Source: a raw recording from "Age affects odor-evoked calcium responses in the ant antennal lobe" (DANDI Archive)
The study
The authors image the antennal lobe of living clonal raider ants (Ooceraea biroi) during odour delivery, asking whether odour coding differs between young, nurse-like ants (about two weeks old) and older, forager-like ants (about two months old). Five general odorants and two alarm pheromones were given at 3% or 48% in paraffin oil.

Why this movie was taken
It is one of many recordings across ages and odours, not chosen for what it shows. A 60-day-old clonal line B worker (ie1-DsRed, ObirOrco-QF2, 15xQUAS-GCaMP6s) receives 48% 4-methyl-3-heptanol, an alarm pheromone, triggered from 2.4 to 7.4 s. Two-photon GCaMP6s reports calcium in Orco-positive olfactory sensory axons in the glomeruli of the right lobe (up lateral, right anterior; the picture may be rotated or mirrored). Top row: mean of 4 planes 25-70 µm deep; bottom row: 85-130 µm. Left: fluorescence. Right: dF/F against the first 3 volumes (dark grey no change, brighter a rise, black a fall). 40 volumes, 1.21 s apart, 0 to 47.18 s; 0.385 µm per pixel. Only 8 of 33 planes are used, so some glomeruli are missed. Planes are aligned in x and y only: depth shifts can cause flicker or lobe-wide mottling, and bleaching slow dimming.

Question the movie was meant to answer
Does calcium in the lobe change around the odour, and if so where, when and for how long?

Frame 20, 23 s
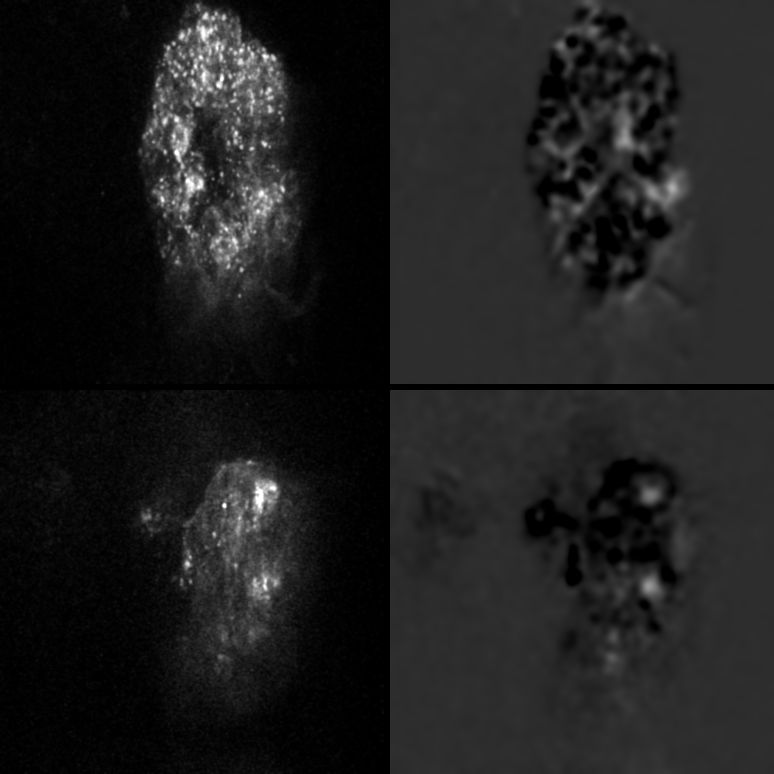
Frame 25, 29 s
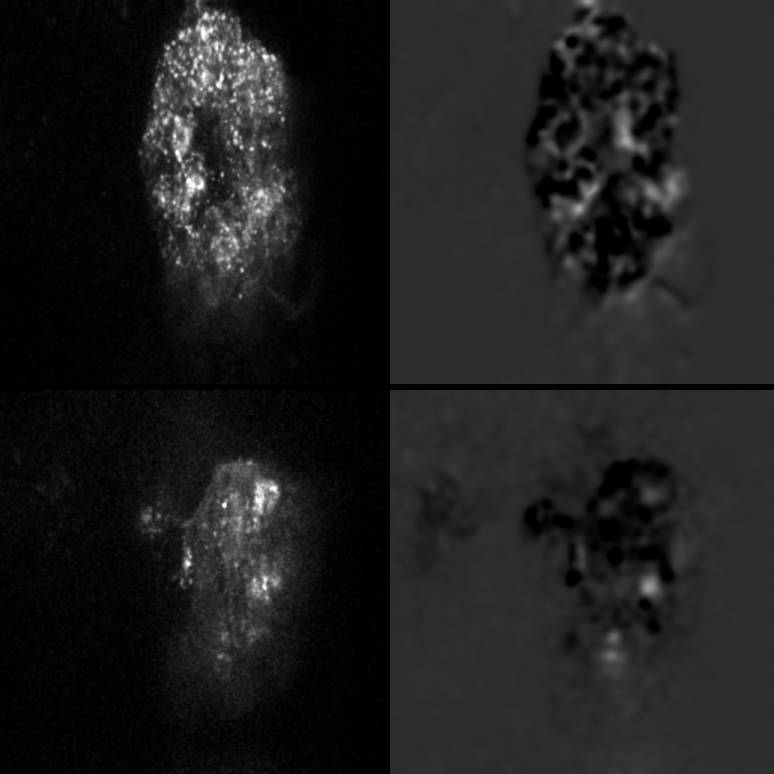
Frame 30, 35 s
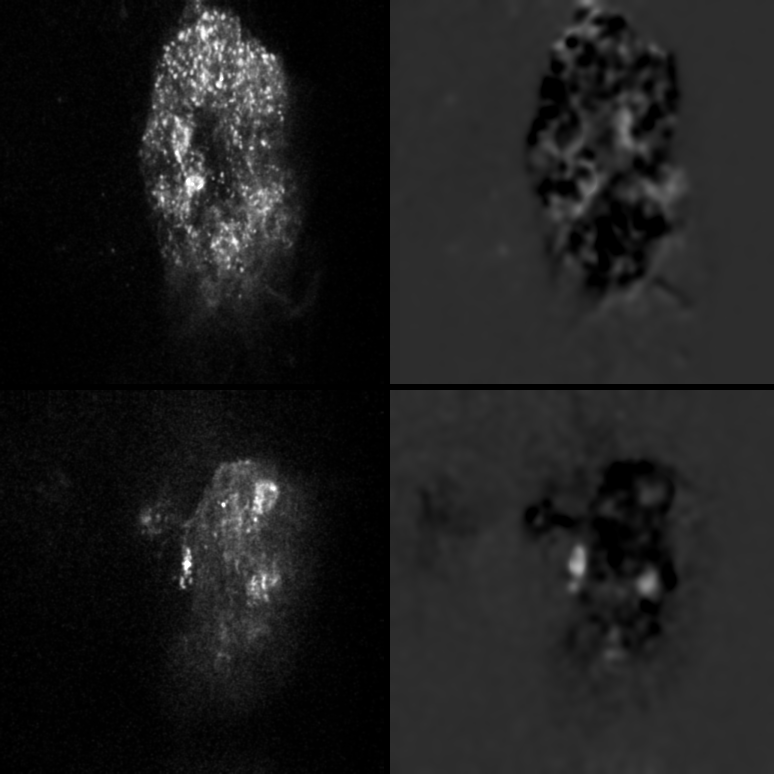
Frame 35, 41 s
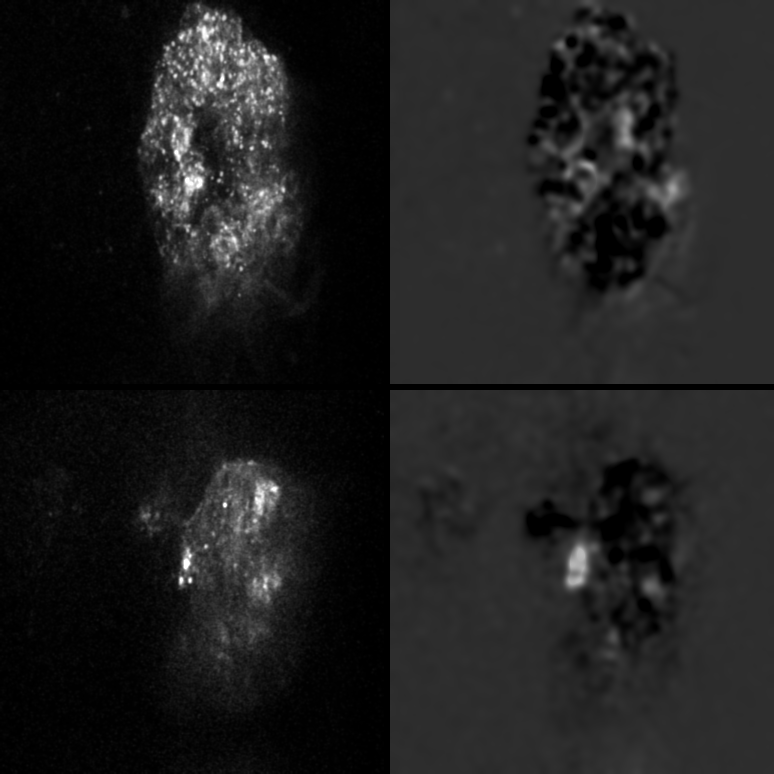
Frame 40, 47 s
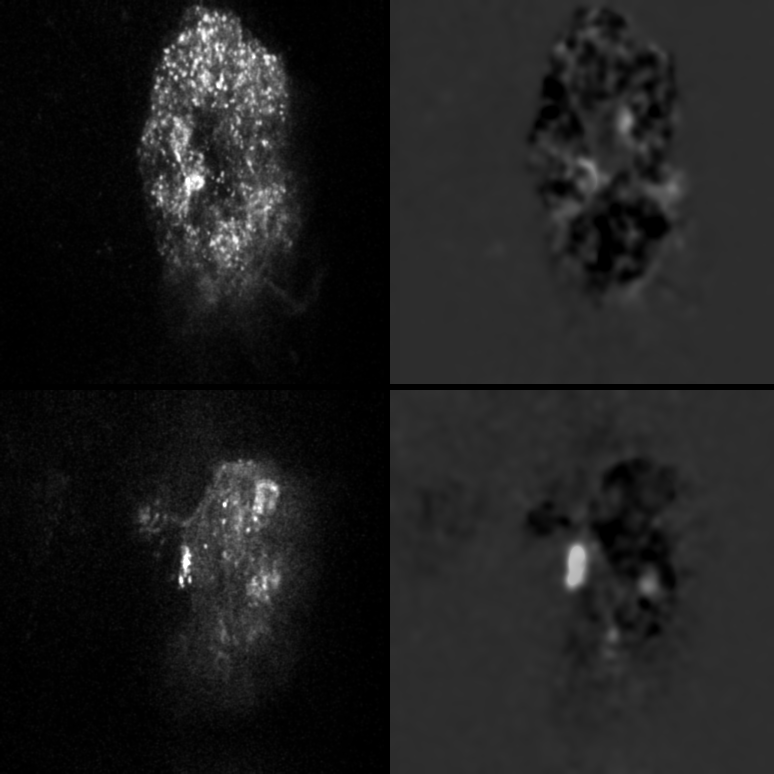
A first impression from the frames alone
A few sensory axon varicosities ramp up late and reach the strongest late gain in the movie. Frames: these varicosities are dark with the early displacement. They begin to recover by about 23 s while the adjacent cluster stays dark, reach rest near 29 s, are clearly bright by 35 s and hold 80-90% above rest to 47 s. They are already visible at 0 s in the same arrangement, so they did not newly enter the view, and they brighten through both the 38 s step and the partial realignment at 44 s. Inference: slow, sustained calcium entry in a few Orco axons, from spontaneous or bursting firing, release from presynaptic inhibition, local injury or light stress, or a very delayed odour effect. Local tilt into better focus is the main alternative. The notes report no such rise in the other pheromone trial of this ant.

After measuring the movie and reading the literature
Few smell-nerve beads brighten long after the odour
In one recording of one ant, a small patch of bead-like smell-nerve endings first dimmed, then rose over about 25 seconds to roughly twice its starting brightness while its measured neighbours did not; movement in depth does not easily explain this but is not ruled out, and nothing ties it to the odour.

What cannot be tested comes first: the movie averages planes 15 um apart, so a sum through depth, the test that would settle this, could not be run. The event is one site in one of six movies.

On the posterior edge of the deep lobe sits a small beaded structure, an elongated body with two dots below it, visible from the first volume. It dims as the whole lobe changes texture, reaching half its starting brightness at 17 s. The body climbs from about 23 s, regains its starting level near 29-30 s and ends 84-93% above it. The dots stay dim to about 33 s, then rise within a few seconds. The separate cluster ends about 20% below rest, two deep glomeruli slightly below, and the connecting fibre close to rest. The observation is confirmed, except that the rise is staggered and the 80-90% level holds only from about 44 s.

The chief danger is depth. Texture shows the brain moving early and partly returning. When late frames are paired with early frames whose surroundings look most alike, the site's two peaks are 2.3 and 2.5 times brighter (1.7 and 2.1 with a tighter surround), ranking 1st and 3rd of 327 deep puncta in six movies, whose 99th percentile is 1.6. One dot roughly doubles with little change in width. Against this, a depth model built on frames 1-20 must extrapolate for the late frames, texture matches are imperfect, late steps coincide with texture jumps, and one punctum elsewhere has a larger model residual. Averaging and plane spacing could still have produced part of the gain through a local tilt. I give focus alone one in four.

The likeliest biology, inferred and not tested, is calcium rising in one or a few sensory axons for reasons unrelated to the odour. The climb begins some 10-16 s after nominal odour offset, while an odour-responsive glomerulus is up by 5-14 s. The second trial of this pheromone in the same ant shows no rise at this position, but at another depth, and in the ethanol trial a nearby point rises 0.32-0.41; the same fibre was not identified in either. One of three other ants has a single bead that rises slowly and fluctuates. Spontaneous bursting, injury and light stress are not separable.

The paper's text, where read, covers odour-responsive glomeruli and does not mention this. The nearest opened work describes spontaneous calcium events in pupal sensory neurons of this species, abstract only. What is left as new is one slow event in adult axon beads. Depth-summed data and the next recording of this ant would decide it.

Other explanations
1) LOCAL TILT OR DEPTH SHIFT ALONE (0.25). For: the ROI dips as lobe texture changes; texture correlation with frame 1 falls to 0.53 locally and returns to about 0.8; steps near frames 15, 31-32 and 36-37 coincide; the late depth state is partly outside the training range; another punctum in the top row, (119,238), gains 1.81x in this movie with a residual of +0.58; other deep puncta reach 1.4-1.6 at matched texture; planes 15 um apart can let structures between them enter. Against: matched-texture ratios, spot width, and neighbours that do not follow; the arrangement was already in view at 0 s.
2) INJURY OR LIGHT STRESS (0.25). For: rise to a plateau without decay, staggered onset, dissected preparation. Against: no swelling measured and no loss of structure; no later recording of this fibre identified. Untested.
3) DELAYED ODOUR EFFECT OR RELEASE FROM INHIBITION (0.10). For: brightness falls during and after the odour. Against: the cluster falls too and the fall tracks texture; late timing; no rise at this position in the second pheromone trial, though at another depth. One trial cannot exclude it.
4) DISPLAY, BLEACHING, SATURATION (<0.02): fixed contrast; xy shift 0.5 px or less; bleaching would dim; saturation lowers the estimate.

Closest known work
NEAREST: PMC13733831 (opened; only the abstract is available): spontaneous OSN calcium events, longer by mid-metamorphosis, in clonal raider ants with GCaMP6s. Same species, indicator and cell class; differs in being pupae, and the abstract does not describe adult axon terminals. Left as new, if real: one slow event in adult axon beads.
PMC11265976 (passages, Methods, captions): same dataset; odour-responsive glomeruli, not late local rises.
PMC5960692 (passages): Drosophila ORN axons have post-odour calcium changes; these evolve at offset and depend on stimulus length, unlike this late onset.
PMC4735300 (passages): tonic ORN firing for minutes after a brief odour, but following an immediate strong response.
PMC2841603 (passages): Camponotus projection neurons, slow return over seconds; other cell class, prompt onset.
Search abstracts only, not opened: PMC10299490 (bee lobe links without stimulus), PMC3264548 (calcium waves after axotomy), PMC8973397 (calcium rise before axon fragmentation).

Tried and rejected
Pure lobe-wide depth shift: unlikely as a full explanation, but the model extrapolates and local tilt stays open. Early dimming as inhibition: not supported; the cluster dims too and it tracks texture. Travelling wave from body to dots: kymograph is stepwise, not monotonic in position, and steps coincide with depth jumps; no speed claimed. Top-row rise above the site as depth evidence: (184,190) is already up by 6-12 s and (171,198) mostly follows texture; inconclusive. Being the largest residual of all: false; one punctum in rec_16047694 exceeds it, +1.79 against +1.45. Claiming absence in the same ant: withdrawn, the fibre is not identified and a nearby point in rec_16043173 rises 0.32-0.41.

